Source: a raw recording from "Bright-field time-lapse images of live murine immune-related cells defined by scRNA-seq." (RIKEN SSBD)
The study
The depositors filmed single live mouse cells in bright field, then isolated each with an automated cell picker and profiled it by single-cell RNA sequencing, which gave its type. One set covers three cell lines (T cell, leukemia, hematopoietic progenitor); another covers primary blood CD4+ T, CD8+ T and B cells.

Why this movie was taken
It is one of many recordings pairing a cell's label-free appearance with its sequencing-defined type; it was not selected for a particular event. This cell was typed as leukemia line; the lines were apparently imaged as a mixture (inferred from the file name). No treatment, stimulus or control is recorded; medium, temperature and substrate are unknown. Greyscale transmitted light, Nikon Ti2-E inverted microscope, 20x objective, one focal plane. Brightness is optical contrast and depends on focus, not a reporter. 30 frames, 1 min apart, 0 to 29 min. The field is a 32 x 32 µm crop, enlarged 4x (0.08 µm per pixel as shown), with fixed contrast and no frames dropped or averaged. The crop appears re-centred on the cell in each frame (inferred), so travel across the dish cannot be read.

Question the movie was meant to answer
What do the outline, internal texture and optical contrast of this cell look like over 29 min, and do they change?

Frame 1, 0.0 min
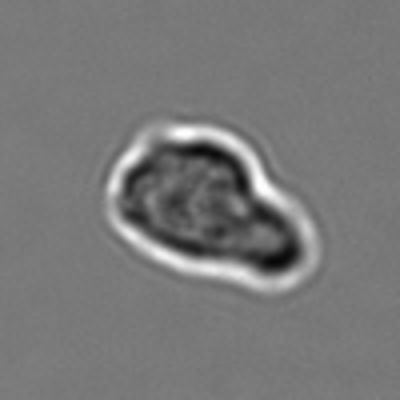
This is a single mouse leukemia-line cell, a blood cell that normally lives in suspension or only loosely attached. Its shape is set by a contractile actomyosin cortex beneath the membrane, pulling against cytoplasmic pressure and a large, comparatively stiff nucleus. In other leukocytes, a locally weakened cortex lets a smooth bleb swell out, actin polymerisation pushes out a lobe or pseudopod, and myosin contraction pulls in the rear as a uropod. The recording asks, without labels or a known stimulus, how far such shape and texture vary over half an hour in a cell whose type is later read from its RNA.

At the start the cell is polarised rather than round: a body roughly 10 µm across narrows through a shallow waist into one blunt lobe, giving a length of about 15 µm. The body's mottled interior probably combines nucleus and organelles, though no nuclear border can be identified. The lobe looks smoother, as if organelle-poor, which would suit a bleb or pseudopod, but a uropod cannot be excluded from one frame. A small irregularity also indents the body's margin opposite the lobe. The sharp, continuous edge suggests an intact membrane, and the asymmetry suggests an active cortex; motion must test that.

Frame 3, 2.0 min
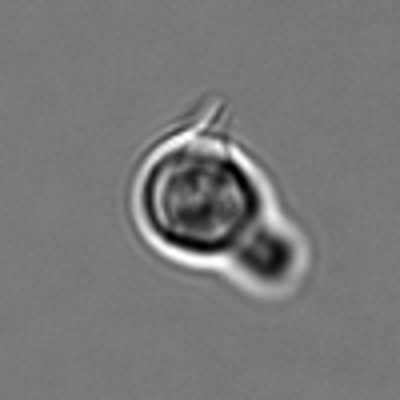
The cell shows that its cortex is active, putting out a thin protrusion opposite the lobe and withdrawing it within a minute. At 1 min a faint, ragged sheet extends about 4 to 5 µm from that side. Its weak contrast suggests a thin layer that excludes the nucleus and bulky organelles, as expected of an actin-driven lamellipodium or ruffle; a smooth pressure-driven bleb fits less well.

By 2 min the sheet is gone, and a narrow projection of about 3 µm stands roughly 80 degrees farther round the margin. That distance makes a new protrusion likelier than a folded remnant of the sheet, though rolling of the body could contribute. The body has rounded up around a circular, textured interior, probably the nucleus with surrounding organelles. The lobe persists behind a sharper neck, its blurred edge suggesting that it lies at another height.

A protrusion opposite a lasting lobe now favours a uropod-like rear over the bleb or pseudopod I preferred earlier, and a very faint strand trailing beyond the lobe hints that this end is tethered. Myosin contraction could explain both the neck and the rounding, though crawling cannot be tested in this re-centred crop.

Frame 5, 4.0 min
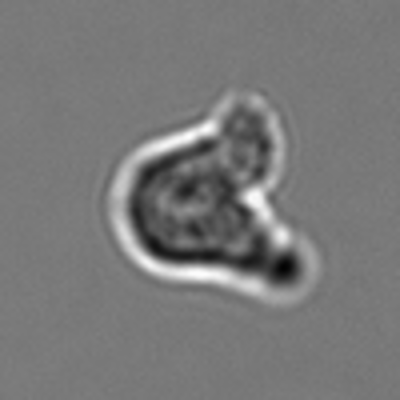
The cell widens a new front within a minute, at the site of the 2 min projection rather than that of the first sheet, then gathers it into a thicker lobe. At 3 min a ragged protrusion roughly 8 µm wide and 5 µm long spreads from that flank, about 130 degrees round from the old lobe. By 4 min it is a well-outlined lobe, about 4 by 7 µm, at nearly a right angle to the old one. Its granular interior suggests that cytoplasm has flowed into what was mostly a thin ruffle. Renewed actin polymerisation probably drove the spread, while myosin tension may have drawn in the sharp cleft beside the lobe.

The opposite lobe first lengthens, then shortens to a compact knob as the body broadens toward it and the neck is partly lost. Contents may be moving forward from a contracting rear, which fits a uropod, although a tilting cell could also look shorter there. The circular interior has lost its clear border, so the nucleus may be deforming or leaving focus. The front has left the side of the first sheet, whereas the old lobe has changed direction by no more than about 15 degrees since the start, so the rear is so far the steadier end.

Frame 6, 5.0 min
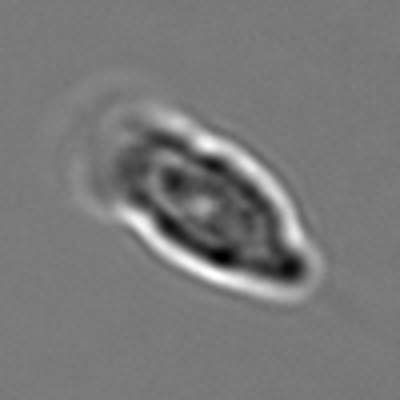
The cell has realigned onto one long axis, with a new thin front directly opposite the persistent knob. Within a minute, the side lobe and its cleft disappear. A faint, broad sheet, roughly 10 µm wide and 5 µm long, now extends from what was a smooth, rounded margin. Its low contrast and the lost sharp edge there suggest a flat lamellipodium, probably driven by branched actin growth, whose nested outlines could be ruffles. Lobe retraction and a new front fit best, though rolling or swinging of the body could contribute.

The body narrows and lengthens to about 20 µm, and the knob tapers into it with little neck left. Cortical contraction along the flanks and rear may be squeezing contents forward, as in amoeboid leukocytes. The pale-bordered oval inside is probably the nucleus, stretched along the same axis.

The front has shifted by roughly a right angle while the knob has kept its direction, which again makes the uropod-like rear the steadier mark of polarity.

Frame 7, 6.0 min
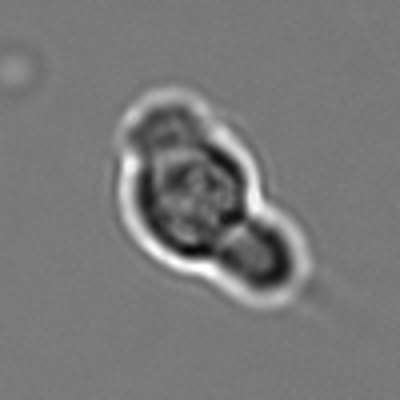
The cell reverses its streamlined shape within a minute, dividing its contents among a front lobe, a rounded body and an enlarged rear lobe. The thin front sheet becomes a well-edged, granular lobe about 6 to 7 µm wide. This repeats the sheet-to-lobe sequence of 3 to 4 min, so actin-driven spreading probably again gives way to cytoplasmic filling, though partial retraction may also thicken it.

The tapered rear swells into a smooth lobe of similar width behind a sharp waist. A ring-like myosin constriction could hold back the nucleus and coarse organelles in the textured, rounder body while fluid cytoplasm passes through, but a tilting cell could also expose more of the rear. The pale band at the neck may be the nuclear edge or a membrane fold.

Faint strands trail from the rear tip, probably retraction fibres or membrane tethers, suggesting some adhesion and supporting a uropod. The rear swelling means the forward squeezing I inferred at 5 min was, at most, brief.

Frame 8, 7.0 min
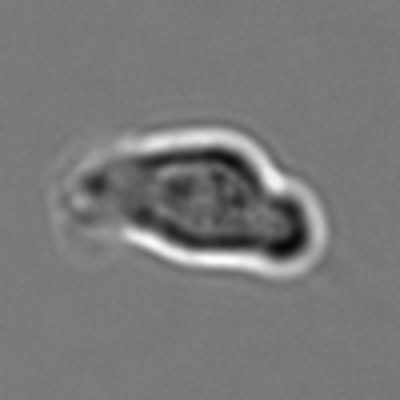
The cell relaxes its three-part shape and spreads a thin front again while its long axis turns by roughly 40 degrees. The granular front lobe gives way to a faint sheet about 6 µm long and 10 µm wide, probably a lamellipodium renewed by actin growth; dark and bright spots within it may be ruffles or organelles left from the lobe. The new front lies some 70 degrees from the old one, but the rear shifts by only about 15 degrees, so the axis turns mainly because the front is rebuilt at another site, not because the whole cell swivels.

The rear waist opens along one flank but keeps a notch on the other, and the pale band across it disappears. The rear interior now merges with the body, and the pale-bordered oval, probably the nucleus, has lengthened. The ring-like constriction I proposed at 6 min was therefore brief, or partly a matter of tilt.

Thin sheets at 1, 3, 5 and 7 min, with compact phases between, hint at protrusion-retraction cycles. One-minute sampling cannot establish their true period.

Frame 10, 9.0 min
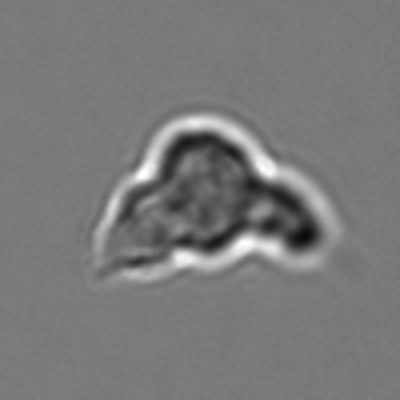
The cell keeps its rear but twice relocates its front. By 8 min the front of 7 min has been withdrawn and the body has rounded up, while a faint sheet about 5 µm long emerges roughly a right angle away, probably a new actin-driven lamellipodium. By 9 min that sheet is gone, leaving a smooth dome, and a granular lobe has formed near the earlier front side. A dark crease along the lobe's edge may be a folded ruffle. Competing actin sites would explain these switches, with cytoplasm filling whichever wins.

The rear knob barely changes direction, so rigid turning cannot explain the switches. The alternation of thin and compact phases hinted at by 7 min fails, since a sheet appears at 8 min as well.

The pale-bordered interior, probably the nucleus, goes from oval to circular, about 8 µm across, by 8 min, as if flank compression had eased. By 9 min its border is indistinct, and the cell arches between front and rear lobes, perhaps through uneven cortical tension.

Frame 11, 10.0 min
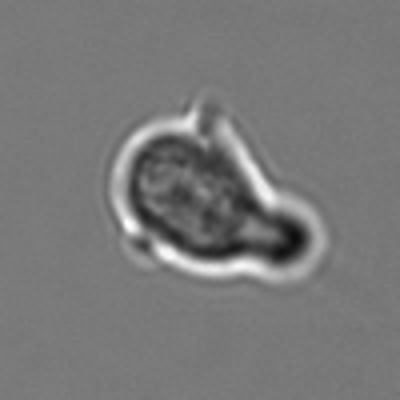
The cell withdraws its large granular front lobe within a minute and packs the contents into one ovoid body, about 11 µm across. Cortical myosin contraction probably drove the retraction. Only a nub about 2 µm wide breaks the margin near the former lobe, most likely a remnant of its folded edge, though a new ruffle would look similar. A short projection, about 3 µm, now rises from the previously smooth dome, on the side where the 8 min sheet appeared. It may be an actin-driven ruffle starting there, so the two sites still seem to compete, with neither dominant.

The rear knob persists in nearly the same direction and regains a clearer neck as the arch between front and rear is lost. The almost straight flank from projection to knob suggests a cortex under tension. The mottled interior stays in the body while the neck looks smooth and pale, consistent with a nucleus too large to enter it. This supports a stable, uropod-like rear with an unsettled front.

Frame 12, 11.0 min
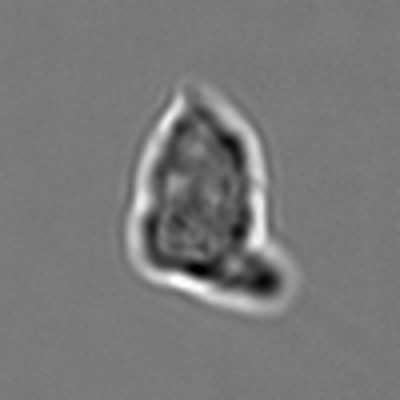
The cell leans toward one of its two front sites, drawing its body out on the side of the former dome. The short projection there becomes the tip of a broad taper, and the body lengthens from an ovoid about 11 µm across to a wedge roughly 15 µm long. The rival nub is gone, leaving a smooth, rounded corner. Mottled contents now reach well into the taper, so cytoplasm and organelles probably followed renewed actin growth, helped by contraction at the base. No thin sheet is visible, although one could have come and gone between frames. A single frame cannot show whether the cell has committed to this site.

The rear knob turns by only about 20 degrees but now lies at roughly 70 degrees to the body's long axis, its neck shortened and partly merged with the base. The body has therefore reoriented around a steadier rear, which a faint strand trailing from it suggests is tethered, although tilt could exaggerate the shortening. The nearly straight basal edge running into the knob suggests cortical tension. A faint pale curve near the base may be the nuclear border, but the nucleus cannot be traced.

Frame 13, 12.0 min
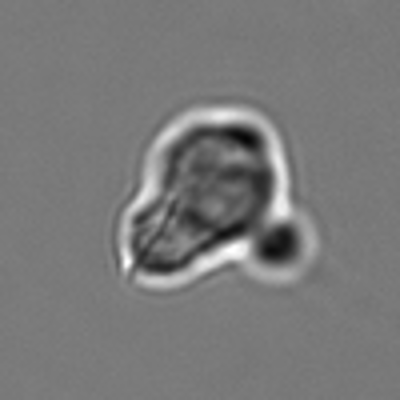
The cell abandons the taper of 11 min, which was only a brief lead, and pushes out a lobe from the rounded corner on the flank where the rival nub had been. Cortical contraction probably drew in the taper, leaving a smooth dome, while actin growth reopened the other site. The new lobe, about 5 to 6 µm wide, is crossed by sharp, fine lines, one running some 7 µm from the body to just past the margin. These suggest folded membrane or stacked ruffles, as with the crease at 9 min, though a fibre lying across the cell is possible.

The rear knob, partly merged with the base a minute ago, rounds into a compact bead behind a tight neck. Ring-like myosin tension could pinch it, with membrane tension rounding it, but a tilt or height change would also hide the neck, so severing cannot be inferred. Its nearly unchanged direction keeps the rear steadier than either front.

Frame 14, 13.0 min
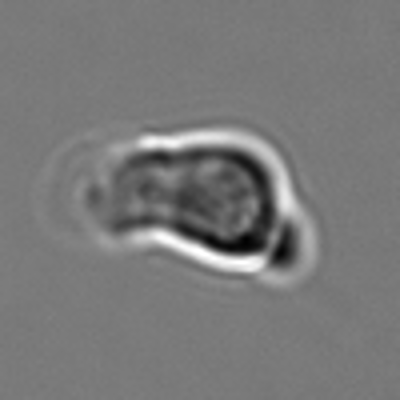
The cell replaces its side lobe and dome with one axis, spreading a single front roughly opposite the rear knob. A very faint, rounded sheet about 6 µm long and 9 µm wide fans out from a blunt column of cytoplasm, most likely an actin-driven lamellipodium; its nested arcs may be ruffles. The front lies between the dome and the 12 min lobe, so those two sites may have merged, although withdrawal of both and a fresh start would look the same.

The body narrows and the whole cell reaches about 22 µm, much as at 5 min, probably through flank contraction. The round, textured region with a pale border, likely the nucleus, sits just ahead of the rear, with smoother cytoplasm in front.

The sharp lines of 12 min have vanished, which favours transient membrane folds over a lasting fibre. The knob flattens against the body behind a thin pale seam, so the tight pinch was brief, and a faint strand beyond it again hints at rear adhesion.

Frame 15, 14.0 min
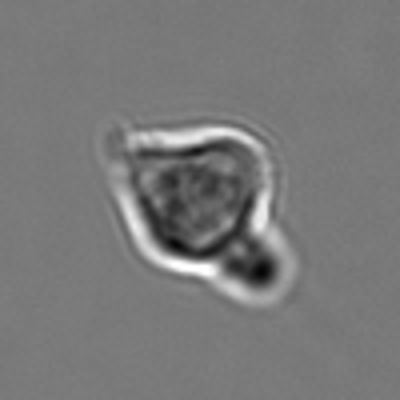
The cell gives up its single long axis within a minute, drawing in its broad front and the cytoplasmic column behind it. The thin sheet shrinks to a faint nub about 2 to 3 µm across at one corner of the body, probably the last of the lamellipodium, folded or still ruffling. The body shortens to an angular block about 11 µm across, and its straight flanks running to that corner suggest a cortex pulled taut by myosin. A smooth shoulder on the opposite flank could be a shallow bleb or a patch at another height.

The rear knob, flat against the body at 13 min, swells to a lobe about 5 µm wide with spots inside, and the pale seam is gone. Contraction at the front may have pushed cytoplasm and small organelles rearward, though tilt could also expose more of the lobe. The mottled region, probably the nucleus, stays outside it, its pale edge now angular toward the neck. A faint strand again trails beyond the knob, in keeping with a tethered, uropod-like rear.

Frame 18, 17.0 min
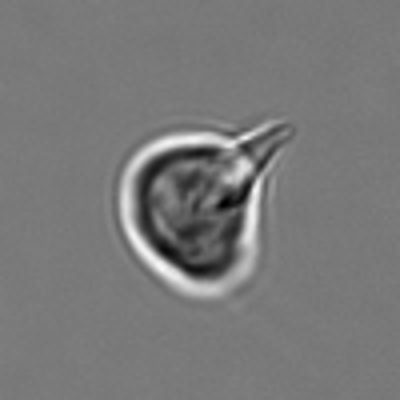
The cell takes in its rear knob, the structure that had outlasted every front, yet keeps the trailing strand at that site. By 15 min the front nub is gone and the knob is a dense bead about 4 µm across, with strands trailing beyond it. By 16 min the body is nearly round, about 12 µm across, with only a small point and dark contents at the former neck. The faint strand still runs outward from that point at 16 min and can just be followed at 17 min, in its earlier direction. The knob's contents were therefore probably drawn in by cortical tension, or through a widened neck, without the rear letting go. In migrating T cells, rear detachment depends on Rho signalling (PMC2808253), which this movie does not report. No detached fragment is visible, though part of the knob could be hidden beneath the body.

By 17 min a pointed projection about 4 to 5 µm long rises from the flank near the shoulder that looked ruffled at 15 min. Its converging edges and the dark crease at its base suggest a folded, actin-rich ruffle rather than a smooth bleb. The former rear is now a broad bulge, so the knob's shape is dispensable while its site seems to persist.

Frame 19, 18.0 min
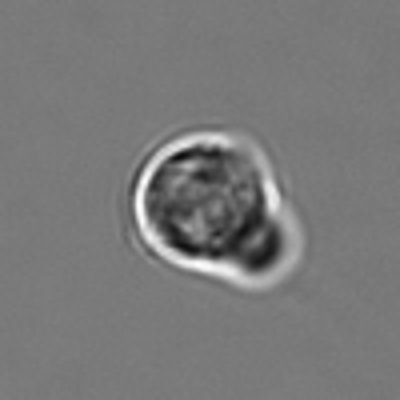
The cell withdraws its pointed ruffle completely and again divides into a round body and one blunt lobe, much as it looked at the start. Where the 4 to 5 µm projection stood, the margin is now smooth and softly outlined, and the dark crease is gone, as expected if the actin-rich fold collapsed and its membrane was taken back into the surface.

The broad bulge at the former rear narrows into a lobe about 5 to 6 µm wide, standing roughly 3 µm beyond an approximately 11 µm body. Renewed myosin tension around its base could have remade the shallow waist, with pressure rounding the lobe; a bleb at this site is also possible. The mottled contents, probably including the nucleus, stay in the body. The lobe's blurred rim suggests that it lies at another height, so tilt may exaggerate its return.

The lobe forms where the faint strand still leaves the cell, which supports regrowth at a persistent, probably tethered rear site, although a partly hidden knob would look the same.

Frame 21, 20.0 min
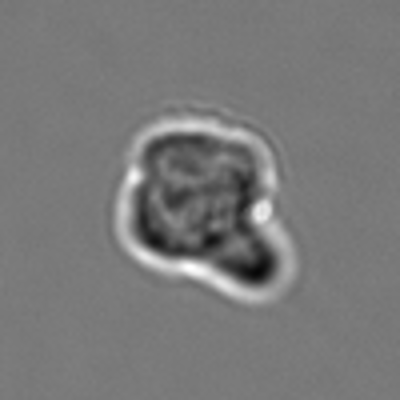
The cell breaks up its rounded body again by raising a broad cap on the side away from the rear lobe, so the compact shape at 18 min was only a pause. At 19 min the smooth margin becomes ragged, with a step on one flank and a small nub over a dark crease on the other, suggesting ruffled or overlapping membrane. By 20 min the cap is about 10 µm wide and 4 to 5 µm deep, set off by a notch on one flank and the rear neck on the other. Actin-driven spreading followed by cytoplasmic filling is likely, although its smooth outline could also fit a broad bleb.

The rear lobe lengthens by only about 1 µm in nearly the same direction, looking longer mainly because its neck deepens, which still supports a persistent rear site. The deepening is mainly on one flank, around a bright spot that is probably folded membrane. That asymmetry suggests local myosin tension rather than an even ring, and nothing here establishes division. The nuclear border cannot be traced.

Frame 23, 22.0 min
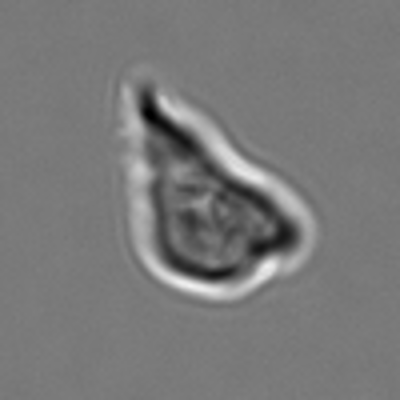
The cell turns its broad cap into a tapering front, then draws that into a point. By 21 min the cap and body have merged into a wedge, with nested arcs near the blunt tip that suggest actin ruffles and make the bleb I allowed at 20 min less likely. By 22 min the wedge is a spike some 7 to 8 µm long, dark along one edge. Folding of a thin front, as suggested at 17 min, or flank contraction could narrow it; a faint fringe beyond the tip may be remaining ruffle.

The bright spot at the neck vanishes as that cleft opens, as expected of a transient membrane fold. The rear first forms a clear knob, then shortens to a blunt corner, swung by about 30 degrees and notched on the opposite flank. Local cortical tension probably shifted sides, although tilt could contribute. The mottled interior, probably including the nucleus, stays in the rounded body, perhaps too bulky for the spike.

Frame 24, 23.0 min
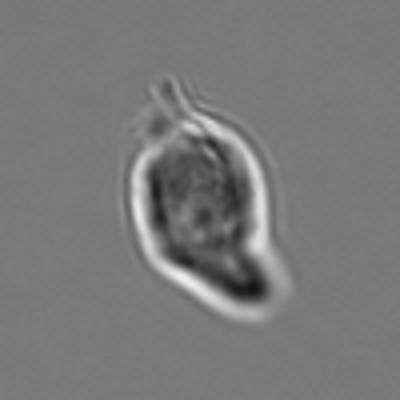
The cell withdraws most of its spike within a minute and realigns into an oval body about 8 to 9 µm wide, with the rear again nearly opposite the former front. Cortical contraction probably returned the spike's contents to the body. What remains is a pair of faint, diverging lines about 3 µm long, with a weak veil and a dark speck beside them. These suggest a thin ruffle or the edges of a collapsing sheet, although retraction fibres would look similar. A short streak just inside the margin there may be membrane folded back over the body.

The rear corner lengthens into a blunt lobe and swings back by roughly 50 degrees, while the front site shifts much less. The notch returns to its earlier flank and the other straightens, as if cortical tension had switched sides again, though tilt could contribute. The swing at 22 min was therefore a one-minute excursion, and the faint strand beyond the rear is again visible along its earlier line, as a tethered rear pulled aside and released would show. The rear can be deflected, but over the recording so far it remains the steadier pole. The mottled interior lengthens with the body, but no nuclear border can be traced.

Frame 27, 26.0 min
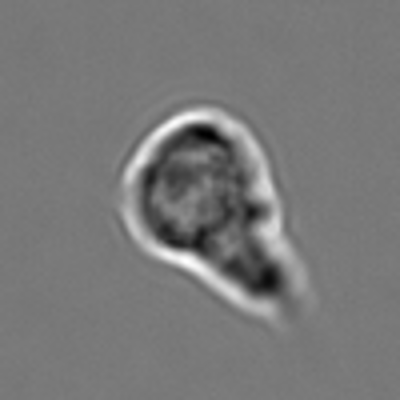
The cell runs another full front cycle, this time along a nearly constant axis. By 24 min it has taken in the remaining ruffle, leaving a blunt shoulder. A contents-filled, tapering front about 6 µm long replaces it by 25 min, stretching the cell to roughly 19 to 20 µm, and faint lines along one flank suggest a thin ruffle beside it. By 26 min that front is gone and a smooth dome stands in its place.

The rear does the opposite: it shortens as the front extends, then lengthens into a blunt taper as the front collapses. Front contraction may push fluid cytoplasm rearward, as suggested at 14 min, though tilt could mimic this; the rear's blurred tip probably lies at another height. The rear holds nearly the same direction throughout, so the swings seen up to 23 min were episodic.

A bright spot at the neck at 25 min probably marks folded membrane. The mottled, rounded interior, likely including the nucleus, stays in the body and out of both extensions.

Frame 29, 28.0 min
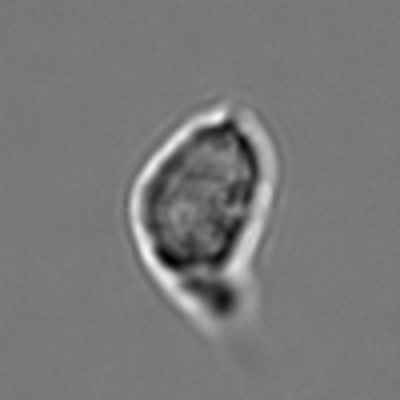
The cell takes its tapered rear back into a compact knob, then stretches again without a clear new front, which suggests that cortical tension outweighs protrusion in this interval. By 27 min the body is nearly round, with a dark-centred knob about 5 to 6 µm wide behind a sharp neck. Local myosin contraction could pinch the neck while membrane tension rounds the knob.

By 28 min the body is an oval drawn to a point opposite the rear, and the knob has become a blunt cone. The break in the edge at that point may be a thin ruffle starting or the last of one. The rear has swung by about 25 degrees since 26 min, and the faint strand beyond it now runs in a steeper line than before, turned the same way. If the strand is a tether, the cell body has probably swung around its anchor, or the anchor has shifted, rather than the rear tearing free.

Fine parallel lines on one flank at 27 min are mostly gone a minute later, as expected of transient membrane folds. The mottled interior, probably including the nucleus, deforms with the body but stops at the neck.

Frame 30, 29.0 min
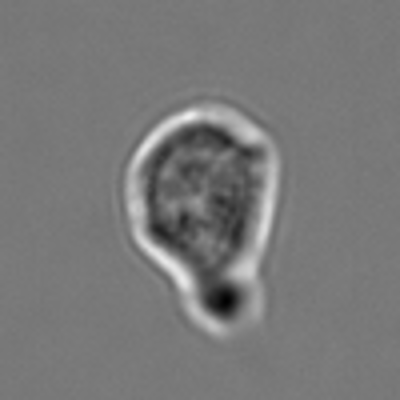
The cell relaxes its pointed front into a smooth dome and rounds its rear cone into a dark-centred knob, so it is still reshaping without a new thin front, probably under cortical tension. The broken edge at the point closes, while a small corner with a dark streak inside stands farther round the same end. This may be the last ruffle folded onto the flank, or a new site starting there, so the break at 28 min cannot be assigned to growth or retraction.

The rear keeps nearly its direction and regains a neck on both flanks. The pale band across it is gone, and the mottled interior, which stopped at the neck a minute ago, now tapers into it. Organelle-rich cytoplasm may be entering, but the nucleus cannot be traced, and tilt could contribute. The strand beyond the rear is no longer clear.

The cell ends much as it began, body plus lobe, with the lobe pointing about 45 degrees away from its starting direction. Its outline changed from minute to minute through reversible remodelling, while the rear lobe recurred without holding a fixed shape.

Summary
This leukemia-line cell stayed whole and active, repeatedly rebuilding a front around a mottled body that probably holds the nucleus, while one end stayed the rear. In other leukocytes, actin growth spreads the front while myosin tension retracts it and shapes the rear; here both are inferred from shape. The cell began as a body with one lobe (0 min). Thin, lamellipodium-like sheets opened at 1, 3, 5, 7, 8 and 13 min, and some were followed by granular lobes (4, 6 min), as if cytoplasm had filled them. Front sites shifted from the first minutes onward, often by 70 to 90 degrees within a minute, before a single axis stretched the cell to about 22 µm (13 min). The rear knob merged with the body by 16 to 17 min, and a lobe stood there again at 18 min, around when the cell's outline was smallest. Later fronts were mainly thicker: a cap (20 min), a spike (22 min) and a taper (25 min). A very faint strand trailed from the rear in most frames, including 16 to 17 min. The cell ended as a domed body with a dark-centred knob (29 min), its rear about 45 degrees from where it began, a turn made mostly in the last few minutes.

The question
The movie answers partly. Outline is answered clearly: it changes within single minutes, from two-part (0 min) to elongated with a faint front (7, 13 min), nearly round (16 min), capped (20 min) and pear-shaped (29 min), with no lasting one-way change in overall form. Texture is answered partly: the body stays mottled and a pale-bordered oval or circle, probably the nucleus, appears at 2, 5, 7, 8, 13 and 25 min, but it cannot be followed throughout. Contrast also changes, weak in thin sheets and strong at the neck (20 min) and in the knob (29 min), but tilt and focus prevent reading it as composition. One cell cannot show which features mark its type. Three other recordings of the same line differ widely: one cell has a similar knob and active ruffles, one is mostly round with small ruffles, and one is larger, round and quiet.

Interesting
1. Front sites switched while the rear usually remained: front direction spread over about 50 degrees (circular standard deviation) against about 18 for the rear. Competing actin sites without a fixed cue could explain this; in neutrophil-like cells, rival fronts compete through mechanical stretching (PMC10150694). The switching is clear, its mechanism uncertain. Faster imaging of F-actin and active Rac, with Arp2/3 inhibition, would test it.

2. The rear may be steady because it is tethered. The strand left the rear along much the same line until about 25 min, persisted while the knob was gone, and turned with the rear at 26 to 28 min. In another cell of this line, a similar knob lasted throughout but swung far round the body, with no comparable strand. I am moderately confident of a link to the rear, less so of its nature: a retraction fibre, a membrane tether or a fibre on the dish could look alike. T-cell uropods are enriched in CD44 linked to ezrin, radixin and moesin (PMC2808253), so imaging these with a membrane dye, cutting the strand, and using low-adhesion dishes would distinguish a tethered uropod from a bleb.

3. Broad, very thin sheets were seen only up to 13 min, with thicker fronts, narrow ruffles or a thin fringe along one flank (25 min) afterwards. Adhesion, tension or light stress may have changed, but my confidence is low, since one-minute sampling could miss sheets. Longer recordings of many cells at varied light doses, with interference reflection imaging of contact, would test it.

